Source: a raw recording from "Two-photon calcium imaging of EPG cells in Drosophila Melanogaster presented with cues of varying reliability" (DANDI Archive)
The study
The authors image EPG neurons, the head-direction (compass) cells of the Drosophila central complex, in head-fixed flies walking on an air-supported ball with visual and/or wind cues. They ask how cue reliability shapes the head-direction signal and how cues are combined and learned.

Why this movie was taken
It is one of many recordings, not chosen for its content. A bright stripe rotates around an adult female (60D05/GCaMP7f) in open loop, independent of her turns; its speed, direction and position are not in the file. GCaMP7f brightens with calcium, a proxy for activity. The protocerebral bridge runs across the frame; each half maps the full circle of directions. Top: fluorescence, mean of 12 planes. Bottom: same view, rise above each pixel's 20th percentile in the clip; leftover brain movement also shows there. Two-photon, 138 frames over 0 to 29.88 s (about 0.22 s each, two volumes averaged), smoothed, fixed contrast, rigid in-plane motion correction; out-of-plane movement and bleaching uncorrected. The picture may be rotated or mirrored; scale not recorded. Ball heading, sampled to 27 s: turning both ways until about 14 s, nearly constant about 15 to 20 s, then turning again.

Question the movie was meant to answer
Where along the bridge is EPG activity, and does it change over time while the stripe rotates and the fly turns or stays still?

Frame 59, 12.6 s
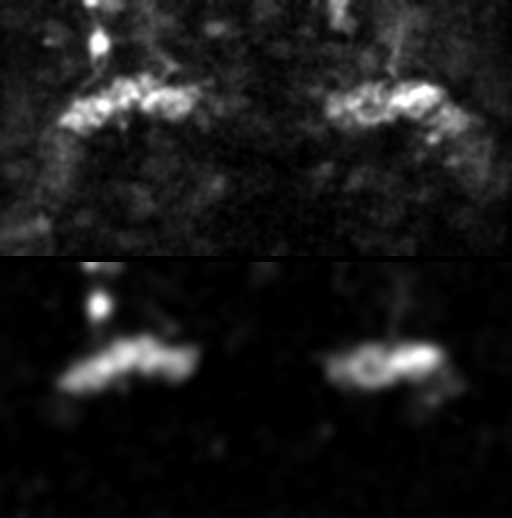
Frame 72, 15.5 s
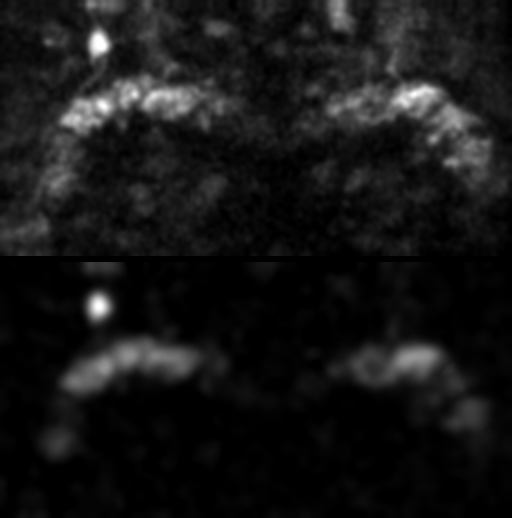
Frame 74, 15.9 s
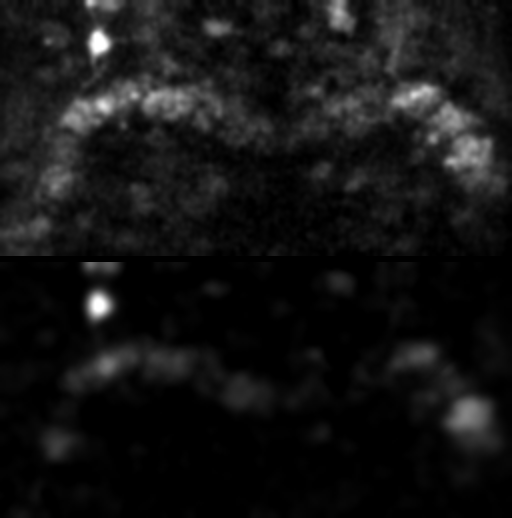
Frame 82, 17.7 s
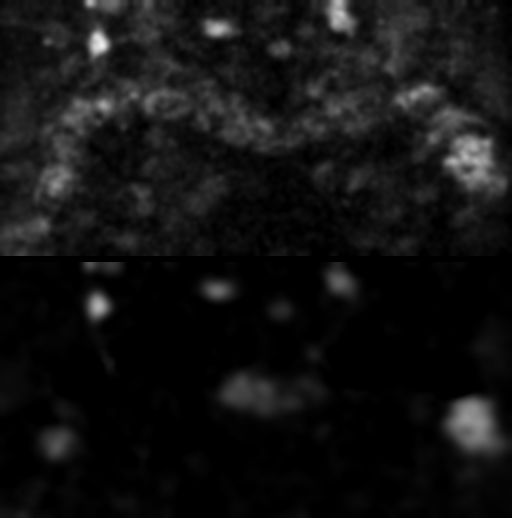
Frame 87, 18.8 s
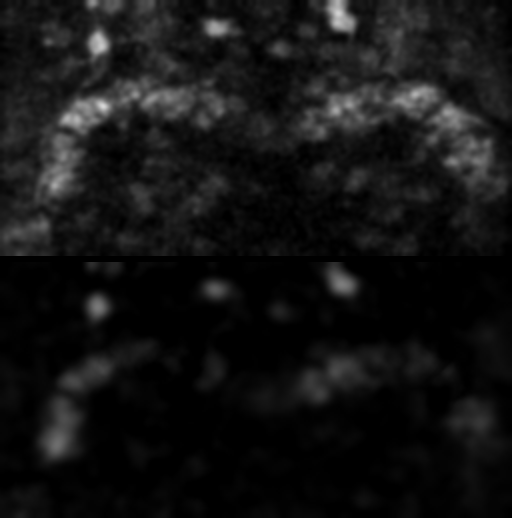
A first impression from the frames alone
Compass activity relocates through a nearly flat state, without sliding, while ball heading is almost constant. Seen: mid-bridge peaks fade from about 14.6 s, distant seam glomeruli rise from 15.9 s, weak calcium covers almost the whole bridge at 17.0 s, and by 17.7 s only seam sites remain compact. The glomeruli between do not fill in sequence. Inference: one attractor state collapses and another wins, with the stripe a possible trigger. The travel direction is unknown, and slow calcium decay exaggerates the overlap of old and new peaks.

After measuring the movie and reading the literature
Fly compass fades, then re-forms half-circle away
Once, in one fly that had stopped turning while a stripe kept circling her, the internal compass signal dimmed, was spread almost evenly for about half a second and came back pointing nearly the opposite way; the cause is untested, and large jumps are already described for this circuit.

EPG neurons hold a bump of activity whose place along the bridge stands for direction. The first reader saw the bump leave mid-bridge and reappear at the seam through a nearly flat state, while the fly was hardly turning. What would settle the cause (stripe angle, unaveraged volumes, z-position, forward walking) is missing, so I separate the event from its explanation.

Seen, once: both halves of the bridge place the bump near 175° until 15.3 s and near 350° from 17.2 s. Between them vector length falls from 0.5 to 0.01-0.09 and contrast to half its median. Background level is steady and in-plane shifts are below a pixel, though a small focus change is not excluded.

'Without sliding' is not secure. Glomeruli beside the seam were already active, the right half steps outward first, the old site briefly recovers, and a third place brightens before the seam wins. This looks like flicker among positions. Averaging two volumes can hide a fast sweep, and calcium decay can stretch the flat period: simulation rules out a 2 s slide but not a swap or fast sweep. A drift fit gave different speeds and directions in different windows, so it does not decide.

Inferred: activity weakened around the stop and the circling stripe moved the weak bump. Other flies' calcium follows the stripe at protocol speeds. But a clear stop-linked drop appears in only 2 of 5 open-loop clips; it is small or absent by some measures in the other three. The same fly kept a compact bump through a stop in her other clip, as did fly 68. The whole combination repeats in 0 of 4 other open-loop clips. Flat or still lower-contrast frames also occur here at 22.2-23.5 s, after turning resumed, and in her other clip outside the stop. Coincidence therefore remains a serious rival, and I put the stop-plus-stripe account at about 45%.

The source paper used this stimulus in Extended Data Fig. 7, which I could not see; the text I read does not describe such an event. The nearest paper I opened, PMC9286743, says jumps beyond about 90° are seen experimentally, the new bump emerging before the old disappears. PMC5440168 links bump amplitude to turning velocity. What remains new is one jump-like relocation coinciding with a stop in one fly. 'Attractor collapse' is possible but untested.

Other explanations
The first two are variants within or beside the best account, so the figures are not meant to sum to 1.

1. FAST CONTINUOUS SWEEP smeared by calcium decay (about 30%). For: drift fit at 15.3-18.5 s peaks at -195 deg/s, 0.66 v shuffle limit 0.61; the shuffle ignores autocorrelation and is lenient. Against: over 15.3-20.5 s the best fit is +135/150; the same test gives +/-270 at 9-15 s, 255-285 at 21-24 s and nothing above its limit at 24-29.9 s, so no single stripe speed emerges. The negative sign also opposes the 178 > 216 > 257° step. Needed: stripe angle, unaveraged volumes.

2. ATTRACTOR JUMP, old state collapsing and new one winning (about 35%). For: old plus new templates without a uniform part fit 15.7-16.4 s (R2 0.47-0.68). Against: R2 0.23-0.35 at 16.6-16.8 s; adding a third place gives 0.27 and 0.60. Needed: as above.

3. FEATURELESS STATE, bump truly lost (about 15%). For: CV and vector near minimum for 0.4-0.5 s. Against: indicator overlap alone can give this.

4. FOCUS OR BRAIN MOTION (about 7%). Against: background level steady, opposite bridge sites change oppositely, halves match before and after. For: the small correlation dip at frames 79-85.

5. BLEACHING: against, brightness recovers after 21 s.

6. CHANCE COINCIDENCE of a spontaneous relocation with a stop (about 25%): one event, and flat frames occur outside stops in this fly.

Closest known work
NEAREST: PMC9286743 (opened), a model paper. It states that jumps are seen in experiments (citing Seelig & Jayaraman 2015 and Kim et al. 2017): for shifts above about 90° the new bump appears and then the old one disappears; smaller shifts slide. Its model also loses the bump above a velocity limit. Same: large relocation with old and new coexisting. Differs: imposed stimulation, no link to stopping.
PMC5440168 (opened): E-PG bump amplitude varies with rotational velocity; blocking P-EN weakens the bump and makes it variable. Same: lower amplitude when not turning. Differs: no relocation through a flat state.
PMC12321575 (opened): source paper; same stimulus.
PMC13450861 (opened): spiking model where uncertainty appears as more bump movement; not this event.
PMC4704792, PMC6320684, PMC7753972, PMC8115876: not in the open collection, not read; Kim 2017 is known here only through PMC9286743.
LEFT AS NEW: only that one such relocation coincided with a stop, n = 1.

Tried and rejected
- Passive decay of the old bump alone: rejected, mid-bridge sites re-rise at 16.1-16.4 s.
- Stripe speed from the main movie's own spectrum: not decisive (58, 84, 150), though the same measure gave one clear protocol speed in four other clips.
- Drift-direction fit: inconsistent between windows, not used as proof.
- Template fits (old, new, third, uniform): fail at frame 77, R2 0.27.
- Phase direction through the flat frames: unreliable below vector length 0.1.
- Fixed-period vector as flatness measure: dips at the seam in flies 63 and 68, so low CV was required too. In the main movie seam bumps at 0-5 s give about 0.4-1.0, so it works there.
- Flatness is not unique to frames 77-79: frames 103, 104 and 109 have even lower CV (0.27-0.31), after turning resumed.
- Nine literature searches: no paper found on a stop-linked or spontaneous jump of this kind; several key papers could not be opened.

